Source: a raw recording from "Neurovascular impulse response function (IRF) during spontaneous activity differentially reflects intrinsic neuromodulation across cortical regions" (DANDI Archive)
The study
The authors image the dorsal cortex of awake, head-fixed mice during spontaneous activity, while tracking pupil, whisking and body movement as signs of arousal. They ask how neuronal activity, neuromodulator release and blood signals relate.

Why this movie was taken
It is one of many resting-state recordings, not chosen for its content; no stimulus is given. Female Thy1-jRGECO1a mouse with an implanted cannula; window over one hemisphere, anterior up (the picture may be rotated or mirrored). Three panels show the same field: left, population neuronal calcium (jRGECO1a); middle, norepinephrine (GRAB-NE); right, total haemoglobin, where dilating vessels brighten. Single cells are not resolved. Grey shows change from each pixel's clip median, brighter is more; contrast is set for this movie. Fluorescence was corrected for haemoglobin absorption, but vessel artefacts can remain; motion and bleaching were not corrected by the preparers. The excerpt is 0-54 s, 181 frames, about 0.3 s apart; in the middle and right panels every second frame is interpolated. Spatial scale not recorded. Behaviour record: pupil 33-43% of eye diameter until 32 s, then up to 50% at 34-36 s; whisking and body movement are highest at 32-34 s.

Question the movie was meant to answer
How do calcium, norepinephrine and blood volume vary over the cortex and over time at rest, and does their relation depend on arousal?

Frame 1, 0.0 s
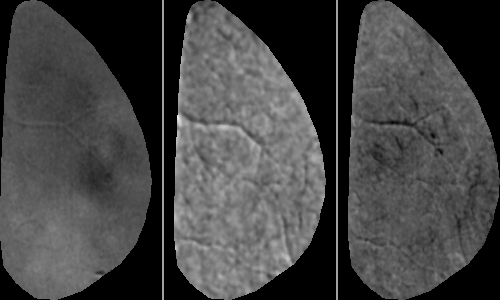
The dorsal cortex of an awake, resting mouse couples three systems here. Thy1-expressing neurons, largely excitatory pyramidal cells, carry jRGECO1a, which reports their pooled calcium and so their summed spiking and dendritic activity. Locus coeruleus axons branch widely through cortex and release norepinephrine, sensed by GRAB-NE. Pial and penetrating vessels set total haemoglobin. In other work, local activity dilates arterioles within a second or two, while norepinephrine rises with arousal and tends to constrict vessels, so blood volume may follow a mixture of the two. The recording asks how that mixture changes over space and with arousal.

At this moment the mouse is quiet, with a mid-sized to small pupil. Neurons in posterior cortex, probably visual and retrosplenial areas, sit above those of a lateral mid-cortical patch, probably somatosensory, whose calcium is well below its own clip median; activity is thus regional rather than synchronized across the hemisphere. Norepinephrine shows no comparable patch, consistent with diffuse release. Haemoglobin is fairly even in the parenchyma but low along a branching surface vessel, which could be narrower than its median. The same vessel has paired bright and dark edges in the GRAB-NE signal, suggesting slight brain movement or residual absorption, so that narrowing is uncertain.

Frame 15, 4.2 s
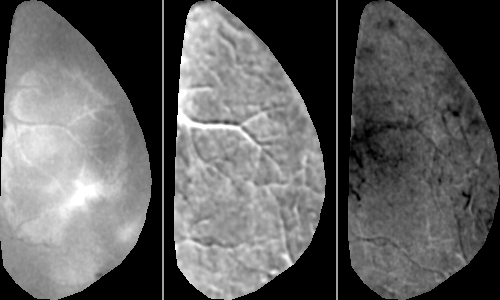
Cortical neurons pass activity between regions within fractions of a second, then join in a much larger, widespread burst. Calcium rises weakly in a mid-hemisphere band at 0.6 s, in a lateral, probably somatosensory, patch by 1.5 s, and along the anterolateral margin from 2.7 to 3.6 s. By 4.2 s it has jumped to about 6% above its median over most of the hemisphere, peaking close to the patch that was quiet at the start, while frontal cortex stays lower. Such speed fits recurrent and long-range excitatory connections, perhaps with thalamic drive, though these frames cannot show where it started.

Haemoglobin meanwhile falls over most of the cortex, deepest medially, from 3.0 to 3.6 s, so the burst cannot have caused it, and it is already recovering as the burst peaks. That recovery is too early to answer the peak and may follow the weaker activity from 3.0 s, a pressure change or movement; dilation to the burst itself is still pending.

GRAB-NE steps up by about 1% across cortex between 3.6 and 4.2 s, with its sharpest relief along vessels. The pupil is at its widest of the quiet period, so a small arousal-linked norepinephrine release is possible, but inert fluorescence can change by as much and a large release is not established.

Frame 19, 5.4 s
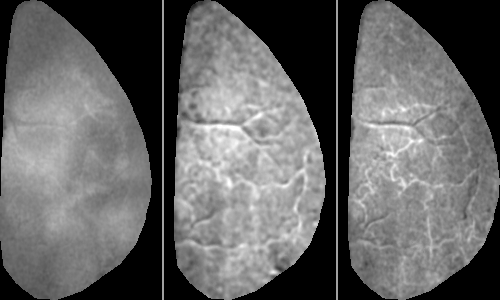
Pial arterioles now dilate about a second after the neuronal burst, a delay that fits neurovascular coupling. Calcium activity shifts from its posterolateral peak to medial central cortex by 4.5 s, while the anterolateral margin also stays strongly active through 5.1 s. The burst is fading but not over at 5.4 s, when calcium is still a little over half its peak. Over the same time the medial haemoglobin deficit fills in, and thin, tortuous, interconnected vessels brighten sharply from 4.8 to 5.4 s. Their form suggests arterioles, whose smooth muscle probably relaxes in response to signals from active neurons, interneurons and astrocytes, drawing in more blood. Dilation begun by the earlier, weaker activity may contribute.

The straighter trunk stays dark and is probably a vein, so my opening suggestion that it had narrowed is weakened.

GRAB-NE dips and then rises again to just over 1% above its median, most in mid-cortical and lateral parenchyma and least frontomedially. The dilating arterioles also appear in this signal, pointing to residual haemoglobin effects, so norepinephrine release remains unproven.

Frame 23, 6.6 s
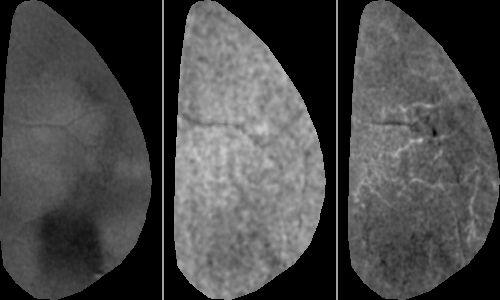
Posterior cortex, probably mainly primary visual cortex, switches quickly between silent and active states after the burst. The burst ends everywhere at 5.7 s, when visual calcium collapses below baseline; part of the area is active again at 6.0 s, cortex recovers broadly at 6.3 s, and by 6.6 s visual cortex drops out as a sharply bounded patch while neighbouring areas stay near baseline. The abrupt border fits an areal boundary, with shared thalamic and recurrent drive synchronizing the area's neurons. Spontaneous bouts of 5-Hz oscillation occur in mouse visual cortex (PMC12894671); sampling every 0.3 s could not follow so fast a rhythm, so the cycle seen here may be an undersampled one.

Central arterioles stay engorged until about 6.3 s and are fading by 6.6 s, outlasting the calcium burst as slow smooth muscle would. Posterior haemoglobin is already lower by 6.0 s, probably too soon for the 5.7 s silence alone to explain.

GRAB-NE stays about 1% above its median and becomes nearly even, with no local surge, so a small diffuse norepinephrine rise is possible. Its vessel pattern fades by 6.0 s while arterioles remain engorged, so brain movement probably contributed to it, not only the residual haemoglobin effects I suggested.

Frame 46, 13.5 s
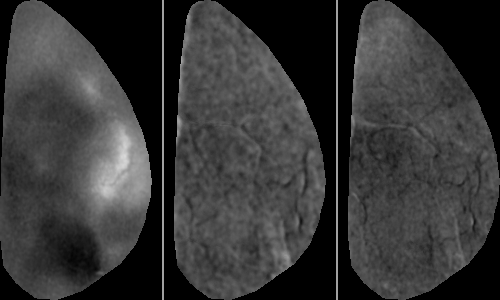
Lateral, probably whisker and face somatosensory, neurons fire in brief, separate bursts while other areas stay quiet. First the visual silence deepens and lasts from 6.6 to 7.5 s, when central cortex falls below baseline too. After a weak, shifting lull, calcium rises at 12.3 s in lateral cortex and a medial frontal patch together, suggesting shared sensorimotor connections. Lateral neurons then drop well below baseline at 13.2 s before peaking along a curved band one sample later, at 13.5 s, as the frontal patch fades. Rebound from brief inhibition or renewed thalamic drive could produce so fast a reversal. Visual cortex recovers at 7.8, 9.6 and 11.1 s but is silent again by 13.5 s, so its on-off cycling continues.

The central arterioles have lost their dilation by about 7.2 s, as haemoglobin falls across the hemisphere. Lateral arterioles, still full at 6.6 s, look constricted by 13.5 s, so dilation to the lateral burst is not yet visible. Frontal haemoglobin is slightly raised relative to the rest from 12.6 s, possibly a delayed response to the 12.3 s activity.

GRAB-NE falls together with haemoglobin between 6.6 and 7.8 s and stays lower and fairly even, so this burst does not accompany a norepinephrine surge; reduced release, bleaching or residual absorption could explain the fall. The trunk's signal flips between 7.8 and 12.3 s, strengthening the case for brain movement.

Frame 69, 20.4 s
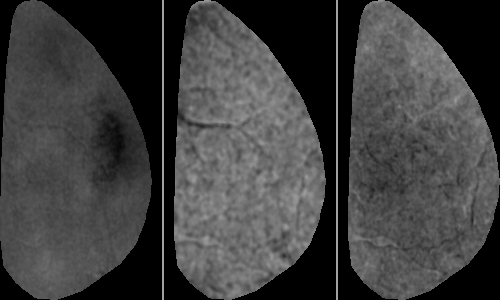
Cortical neurons swing between regional bursts and deep suppression, once over the whole hemisphere. By 14.7 s the lateral burst is over, with residual activity just posteromedial to it. Visual cortex is low in most samples from 13.5 to 16.8 s but fires at 15.0 s, so its quiet spell is broken rather than continuous. At 17.1 s calcium falls in nearly all areas to the deepest hemisphere-wide silence so far, deepest in visual and lateral cortex, and recovers within 0.3 s. A shared withdrawal of thalamic or recurrent drive, or fast rhythmic activity sampled at a trough, could explain so brief an event. Visual cortex is active again at 18.3 s. Lateral and parietal neurons are suppressed from 18.9 s, anterolateral neurons fire strongly at 19.5 and 19.8 s, and at 20.4 s only the lateral band remains clearly low.

Haemoglobin climbs in lateral and frontal cortex to a small peak near 15.0–15.6 s, consistent with delayed dilation to the lateral burst, but then falls over the whole hemisphere by 17.4 s. That fall follows the neuronal silence by only 0.3 s, too soon to be its vascular response; pressure changes or movement are likelier.

GRAB-NE rises by about 1% across cortex between 14.4 and 16.2 s and settles higher than before, which argues against bleaching as the sole cause of its earlier fall. Diffuse norepinephrine release without large pupil dilation is possible, but a change this small could also be artefact.

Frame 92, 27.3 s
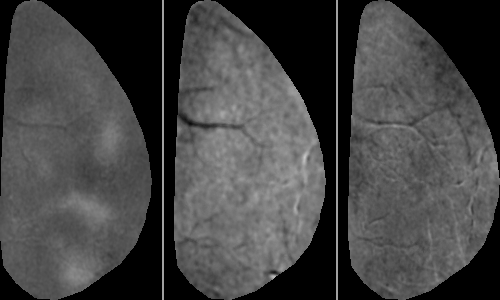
Cortical neurons alternate between hemisphere-wide silence and activity, with areas recruited in changing combinations. Lateral neurons are the last to drop out: they are near baseline at 20.7–21.0 s, most other cortex falls silent at 21.3 s, and the lateral patch reaches its low only at 21.6 s, when an anterolateral focus is already active. By 22.5 s lateral somatosensory cortex is active again. Medial and central patches lead at 24.0 s, and by 24.9 s most areas are active except a visual patch. The sharpest exchange follows: at 26.4 s a compact lateral patch fires while parietal and visual cortex are deeply silent, and at 26.7 s it falls quiet as medial central neurons burst. By 27.3 s, only separate lateral, parietal and visual patches remain. Shared thalamocortical drive, followed by adaptation or inhibition, could explain this.

Haemoglobin peaks at 25.2 s, then drops over the whole hemisphere to its lowest by 26.4 s, even around the active lateral patch, and recovers by 27.3 s. Similar swings recur every two to three seconds, so local coupling does not explain them; breathing or pressure changes, undersampled here, vasomotion or movement may contribute.

GRAB-NE is slightly raised at 24.9–25.8 s while neuronal activity fades, then falls with haemoglobin by 26.4 s, so part of this signal probably follows blood volume. Its sharp vessel relief at 21.6–22.8 s probably reflects brain movement.

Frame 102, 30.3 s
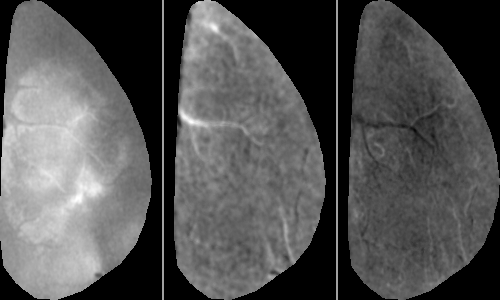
Cortical neurons go from scattered, patchy silence to the strongest and widest burst of this interval within 0.6 s. Calcium falls deeply at 27.9 s, most in visual and lateral central cortex, while the anterolateral margin stays active; it rebounds at 28.2 s and then hovers slightly below baseline. A lateral, probably somatosensory, focus fires at 29.4 s and fades by 29.7 s, when visual cortex is again silent. Medial central neurons lead at 30.0 s, and by 30.3 s medial, central and posterior areas are active together, peaking along an oblique, probably parietal, band; the frontal pole and lateral margin join less. Spread by recurrent excitation from medial cortex or shared thalamocortical drive could explain this order.

The burst precedes the recorded pupil dilation and peak movement by about 2 s or more. GRAB-NE shows no matching parenchymal surge; its trunk signal flips by 29.4 s, probably from brain movement.

Medial arterioles brighten faintly at 27.6 s, about a second after the medial central burst at 26.7 s, as local coupling predicts. Haemoglobin then falls over the hemisphere at 28.2 s, recovers to its median by 29.4 s and dips again; dilation to the 30.3 s burst is still pending.

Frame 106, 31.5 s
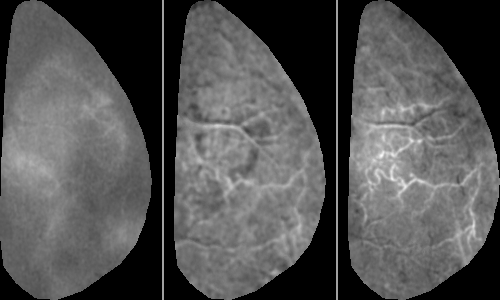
Pial arterioles dilate widely within about a second of the burst, repeating the sequence at 4.2–5.4 s and strengthening the neurovascular coupling reading. Neuronal activity first breaks up by area: visual cortex drops sharply at 30.6 s behind a clear border, though most of it stays above baseline, medial central cortex peaks at 30.9 s, a posterolateral patch persists through 31.2 s, and calcium is fading everywhere by 31.5 s. Haemoglobin, still low at 30.6 s, climbs by 31.2 s in tortuous medial arterioles and nearby parenchyma, probably answering the burst's onset rather than its medial peak.

Dilation also reaches branches running to the lateral margin, where calcium rose less; at 31.2 s these have filled less than the medial branches. Upstream arteries may be recruited by signals conducted backward along the vessel, as reported for stimulus-evoked dilation in awake mice (PMC7481125), though local activity could contribute.

The same arterioles appear in GRAB-NE, suggesting residual haemoglobin effects, while frontal signal changes little. No clear norepinephrine surge accompanies this dilation, and the recorded pupil enlargement is still to come.

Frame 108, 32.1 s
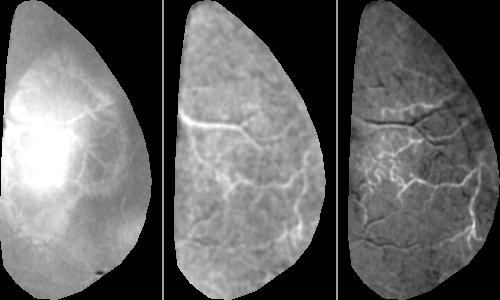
Medial central neurons, probably in limb and trunk sensorimotor cortex, fire in the strongest burst so far, just as the behaviour record enters its peak of whisking and body movement. At 31.8 s visual cortex was silent and only a thin lateral band was active; by 32.1 s calcium exceeds the display range medially, with weaker but substantial recruitment of frontal, parietal and posterior cortex and a relatively spared lateral patch. Motor commands and sensory feedback from the body probably combine here, unlike in the earlier resting bursts.

GRAB-NE begins to rise from frontal to posterior parenchyma, consistent with diffuse norepinephrine release as arousal begins, before the recorded pupil peak. It is so far no higher than during the 4.2–6.0 s episode, and this sample is interpolated, so the onset is uncertain. In other work inert GFP brightened by about 1% at locomotion onset (PMC12119086), and vessels stand out in both fluorescence signals here, so movement or haemoglobin correction may contribute.

The lateral arteriole trunk has caught up with the medial branches by 31.8 s. Arterioles then remain dilated, but parenchymal haemoglobin and the venous trunk drop. Norepinephrine-driven constriction would probably be slower, so pressure changes or brain movement are likelier; dilation to this burst is still pending.

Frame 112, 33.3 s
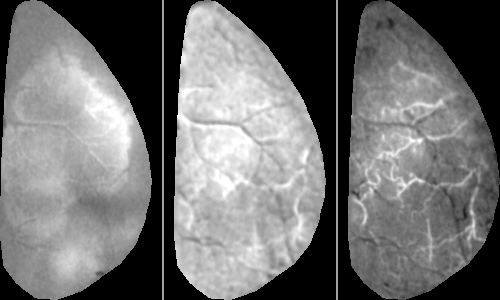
Activity spreads over nearly the whole hemisphere as whisking and body movement peak, then its centre moves from medial to anterolateral cortex. At 32.4 s visual, retrosplenial, frontal and lateral neurons all join the medial ones, giving the widest and strongest calcium rise of the recording so far, about 9% at the median. Medial central calcium stays beyond or near the display limit to 32.7 s, then declines stepwise to about half by 33.3 s, while an anterolateral band, probably whisker and face somatosensory cortex, stays near its own peak. A posterolateral patch responds less than its neighbours but is still well above baseline. A shift from trunk and limb signals to whisker feedback is plausible.

GRAB-NE is about 2% above its median by 32.4 s, clearly more than in the resting episodes, and stays high from frontal to posterior cortex after medial calcium declines, strengthening the case for norepinephrine release. Its brighter central patch lies where arterioles dilate and could partly be haemoglobin correction error, and the trunk's flip again suggests movement.

Parenchymal haemoglobin is low at 32.4 s, then medial and anterior arterioles fill from 33.0 s, the pending response about a second after burst onset. Norepinephrine has thus not prevented dilation, though its constriction may lag.

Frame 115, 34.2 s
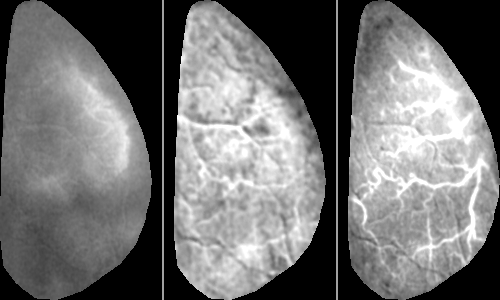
Arterioles over anterolateral cortex now dilate more strongly than at any earlier point, while neurons there keep firing. Anterolateral calcium stays near its peak through 33.6 s and is still about 9% above its median at 34.2 s, when posterior cortex has returned to near baseline. Along the central arteriole, medial segments are near their peak by 33.6 s while the lateral trunk is only about halfway there, and it fills by 34.2 s, exceeding the display range. If this is a middle cerebral artery branch fed from the lateral side, dilation arrives upstream last, as in the retrograde dilation reported in awake mice (PMC7481125). Anterior branches, however, fill along most of their length together, and neuronal activity itself moved from medial to lateral cortex, so local coupling could give the same order. The nearby parenchyma fills too, as local coupling predicts.

GRAB-NE reaches its highest level, about 2.6%, at 33.6 s, when its map closely resembles that of blood volume, then turns patchy and drops along the lateral margin as haemoglobin there rises further. Neither the local brightening nor the local drop can be read simply as norepinephrine; imperfect absorption correction probably contributes to both. Arousal-linked norepinephrine, if released, has still not visibly opposed dilation as the pupil widens.

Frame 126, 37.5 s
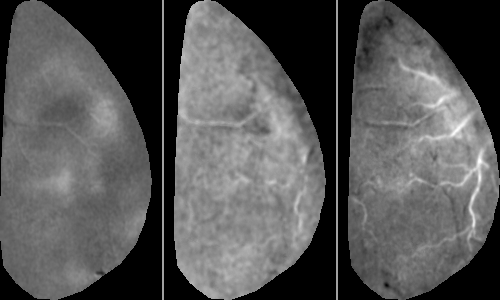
Blood volume over anterolateral cortex overshoots and then settles at a plateau while neurons there keep firing at a reduced rate. Calcium in the probable whisker and face band, about 12% at the movement peak, runs at roughly 7–9% from 34.5 to 36.9 s, then falls by 37.5 s to a small anterolateral patch, with a separate central patch active. Haemoglobin in the anterolateral parenchyma peaks near 34.8 s, loses about half its excess by 36.0 s and then holds steady, well above its median. Medial tortuous arterioles empty as expected after medial activity declined between 33.0 and 34.2 s, whereas the larger lateral trunks stay distended and narrow only gradually.

Much of this fall could simply follow, after a second or two, the drop in neuronal activity from its movement-related peak, and a slight fall occurs everywhere. The lateral loss is somewhat larger than the local calcium decline, so delayed norepinephrine constriction, arriving near the recorded pupil peak, may add to it, as could adaptation of the vascular response, pressure changes or movement.

GRAB-NE falls from about 2.6% to near its median by 36.0–36.6 s, consistent with clearance, but rises again across cortex to nearly 1% by 37.2 s. Its lateral deficit also eases by 37.2 s without a further large fall in haemoglobin, so absorption error explains that deficit only partly.

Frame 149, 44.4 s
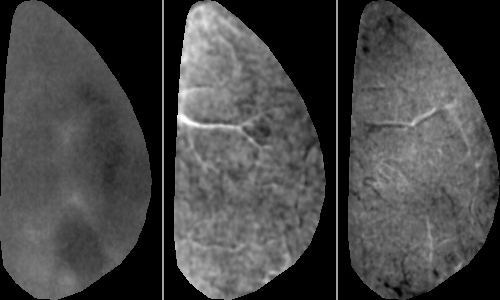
Cortical activity flares once more across areas before lateral somatosensory neurons enter prolonged suppression, as the aroused state probably winds down. Calcium fills the lateral band at 38.7 s and at 39.0–39.3 s involves visual and most other cortex. Medial central neurons fire again at 40.2 s and at 41.4–41.7 s, while the lateral band drops below baseline by 40.8 s and stays mostly low to 44.4 s. Adaptation, inhibition or loss of whisker feedback could explain this. Visual and retrosplenial neurons burst at 43.8–44.1 s, after which a bounded visual patch drops out again at 44.4 s.

Lateral and anterolateral parenchyma gains a little blood by 39.6–39.9 s, about a second after the lateral burst, and medial haemoglobin rises at 42.6 s, about a second after the 41.4 s medial burst, so local coupling still works. Meanwhile the distended arterioles narrow, anterior branches before the posterolateral trunk, and most lose their excess volume by 42.0 s.

GRAB-NE reaches a second broad peak of nearly 2% at 39.0–40.2 s, so its earlier decline was not final clearance and a second norepinephrine release is plausible while the pupil remains wide. It then falls to its median by 41.4 s, together with an abrupt hemisphere-wide drop in haemoglobin, so movement or absorption error probably shares in that fall. Norepinephrine's role in the narrowing stays unproven.

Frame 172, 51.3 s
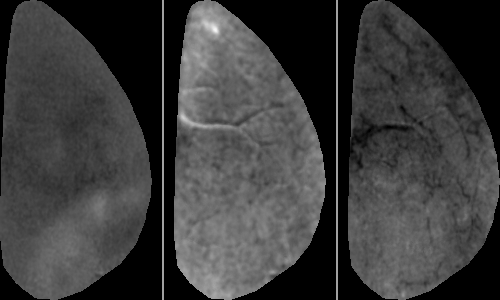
Posterior cortex fills with blood after a brief visual burst, then neuronal activity continues in short-lived regional patches. Visual and retrosplenial neurons fired at 43.8–44.1 s and are mostly quiet or silent from 45.0 to 46.5 s. A posterior vessel, probably an arteriole, brightens in haemoglobin from 44.4 s, is nearly full by 45.6 s, peaks around 46.8 s and loses most of its excess by 49.2 s. The onset fits local neurovascular coupling, while the long, late filling outlasts the burst by several seconds; slow smooth-muscle recovery, conducted dilation or weaker unsampled activity could sustain it.

Lateral somatosensory suppression lifts only partly: its curved band is low again at 48.9 s. Parietal neurons are active at 48.0 s while visual and anterolateral cortex are low, anterolateral and central foci at 50.1 s, and an oblique posterior band at 51.3 s while anterior cortex is quiet. Haemoglobin falls over the hemisphere from 49.8 to 51.0 s, leaving dark medial vessels at 51.3 s. So general a fall points to pressure changes or movement rather than to medial neurons alone, and the trunk's reversal implicates movement too.

GRAB-NE loses its frontomedial excess by about 46–48 s, consistent with waning norepinephrine, and then fluctuates around its median without a sustained rise. The filling posterior vessel also appears there, probably through residual haemoglobin absorption.

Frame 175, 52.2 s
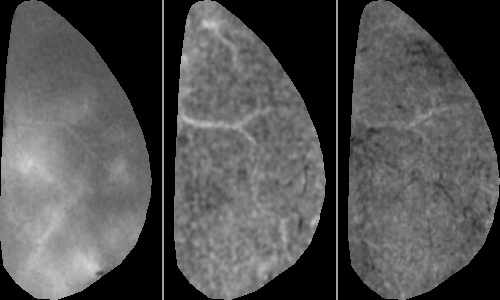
Cortical neurons join in another widespread burst, about half the size of those near 4 and 30 s. Calcium drops across central cortex at 51.6 s while a posterolateral focus, probably parietal or posterior somatosensory, stays active beside weaker anterolateral and posterior patches. By 51.9 s activity spans medial and central cortex and peaks next to that focus; by 52.2 s the peak has moved to medial central cortex, an oblique posterior band and a visual patch, sparing the frontal pole. The surviving focus could seed recurrent excitation, but shared thalamocortical drive would look similar at this sampling. Silence alone does not explain the burst: the deeper hemisphere-wide lows at 7.5, 17.1 and 21.3 s led only to weak rebounds.

The medial and anterior haemoglobin deficit is already filling at 51.6 s, before the burst, and is gone by 52.2 s, so it is not dilation to this burst, which remains pending. So fast a reversal favours movement or pressure changes.

GRAB-NE shows no matching parenchymal surge, so a synchronized burst again occurs without detectable norepinephrine release.

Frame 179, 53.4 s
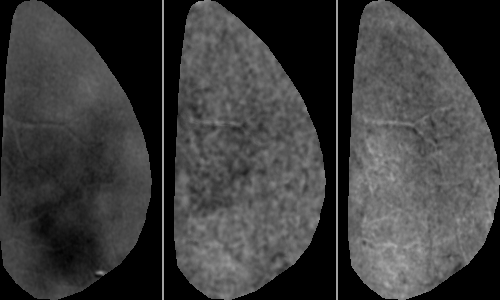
Visual and central neurons fall into deep silence while blood volume above them rises modestly, a weaker version of the burst-to-dilation sequences near 5 and 31 s. The burst ends in stages: by 52.5 s the medial peak has faded while an oblique posterior band and a visual patch persist, with weak recruitment of medial and anterolateral cortex at 52.8 s. Lateral central calcium is low by 53.1 s, then the still-active visual patch collapses within one frame into deep suppression at 53.4 s. Adaptation, inhibition or withdrawn thalamic drive could each explain this.

Haemoglobin rises first over medial central cortex at 52.8 s, then in posterior parenchyma by 53.4 s, roughly following the order of the burst's peaks about a second later. Each area gains only about half a micromolar, and tortuous arterioles barely stand out, as expected after a smaller burst. Silence and raised blood volume coexist because the vascular response lags.

GRAB-NE falls over central cortex but stays higher posteriorly, though both gain blood, so uniform absorption error cannot explain the pattern. Locally reduced norepinephrine is possible, but the change is within the range artefacts can produce and the trunk's reversal implicates movement.

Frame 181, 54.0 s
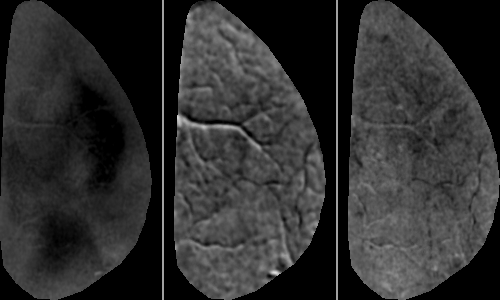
Suppression now spreads over nearly the whole hemisphere, deepest in lateral somatosensory cortex. At 53.7 s calcium falls across anterior central and lateral cortex while the visual patch stays silent. By 54.0 s medial central neurons remain low and visual suppression eases only slightly, while the curved, probably whisker-related, band drops to the bottom of the display range. This is the deepest general silence since 17.1 s and has lasted longer. Lateral cortex joined the preceding burst only weakly, so adaptation to its own firing is a poor explanation there; withdrawn thalamic drive or recruited inhibition is likelier.

Posterior and medial haemoglobin loses much of its excess by 54.0 s, and several lateral vessels darken. The fall spans the whole hemisphere and is too fast to be a response to the lateral silence. Brain movement probably contributes, since GRAB-NE simultaneously develops strong paired edges along vessels. The central GRAB-NE deficit evens out because the rest of cortex falls as well, so the local norepinephrine reduction I suggested is doubtful.

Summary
Excitatory neurons of the dorsal cortex activate by area, and arterioles answer about a second later; GRAB-NE varies more slowly and diffusely but is only partly interpretable as norepinephrine. At rest, widespread bursts at 4.2 and 30.3 s were followed by filling of tortuous arterioles at 5.4 and 31.2–31.8 s; a burst half that size at 51.9–52.2 s drew only a weak rise by 53.4 s. Smaller local bursts also had local answers, medially at 26.7 then 27.6 s and posteriorly at 43.8 then 44.4–46.8 s. Between bursts, areas acted separately: at 13.5 s lateral, probably whisker and face somatosensory, cortex fired while visual cortex was silent. At 17.1 s nearly the whole hemisphere fell silent for one sample. With movement, medial neurons led at 32.1 s, nearly all areas joined at 32.4 s, and GRAB-NE climbed to its peak at 33.6 s. Activity stayed longest in anterolateral cortex, whose arterioles dilated most at 34.2–34.8 s; parenchymal blood volume then settled to about half its excess by 36.0 s while those neurons fired at a reduced level to 36.9 s. After a further burst at 38.7–39.3 s and a second GRAB-NE peak at 39.0–40.2 s, lateral neurons were mostly suppressed, and larger arterioles narrowed by 42.0 s. The clip ends in hemisphere-wide suppression. Smooth-muscle relaxation probably sets the vascular delay; the frames do not show its messengers.

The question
The movie answers partly. Calcium varies by area within fractions of a second (13.5, 26.4, 54.0 s), sometimes faster than the sampling can follow. Blood volume follows it by about a second (4.2–5.4, 30.3–31.2, 43.8–45 s), but it also swings over the whole hemisphere every two to three seconds at rest without matching local activity (17.4, 26.4, 51.0 s), perhaps from breathing, pressure or movement. GRAB-NE is broader. Its rises of about 1% at rest (4.2, 14.4–16.2 s) are no larger than those of a norepinephrine-insensitive sensor in another mouse, which rose by about 1% as that pupil widened, and other work found widefield GRAB-NE responses resembling those of inert GFP (PMC12119086). The rise above 2% at 32.4–33.6 s, with movement and before the pupil peak, is the best candidate for release, though its map then resembled blood volume. Coupling persists during that arousal, so norepinephrine did not prevent dilation. The lateral blood-volume fall after 34.8 s could include delayed constriction, but calcium had also declined, and one arousal episode cannot establish dependence.

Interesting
1. A probable visual area repeatedly falls silent behind a sharp border (6.6–7.5, 13.5, 26.4, 53.4 s) and can switch on or off between samples. Thalamic drive or recurrent circuits may switch it as a unit, and an undersampled 5-Hz rhythm, known in mouse visual cortex (PMC12894671), could look like this. I am confident of the pattern but unsure of area and cause. Faster imaging with retinotopic mapping and silencing of visual thalamus would test this.

2. Dilation appears in medial branches before lateral trunks, at 31.2 then 31.8 s and again at 33.6 then 34.2 s, possibly travelling upstream as reported in awake mice (PMC7481125). Confidence is moderate to low, because anterior arterioles filled along their length together and neuronal activity also moved laterally. Fast two-photon diameter measurements during focal stimulation, with and without endothelial Kir2.1 channels, could separate these.

3. Anterolateral blood volume overshoots at 34.8 s and settles to a plateau while neurons keep firing. Norepinephrine may trim the response, or it may simply track the decline in activity. Confidence is low with one episode. Many movement bouts matched for calcium, with and without adrenergic blockers, would separate these.

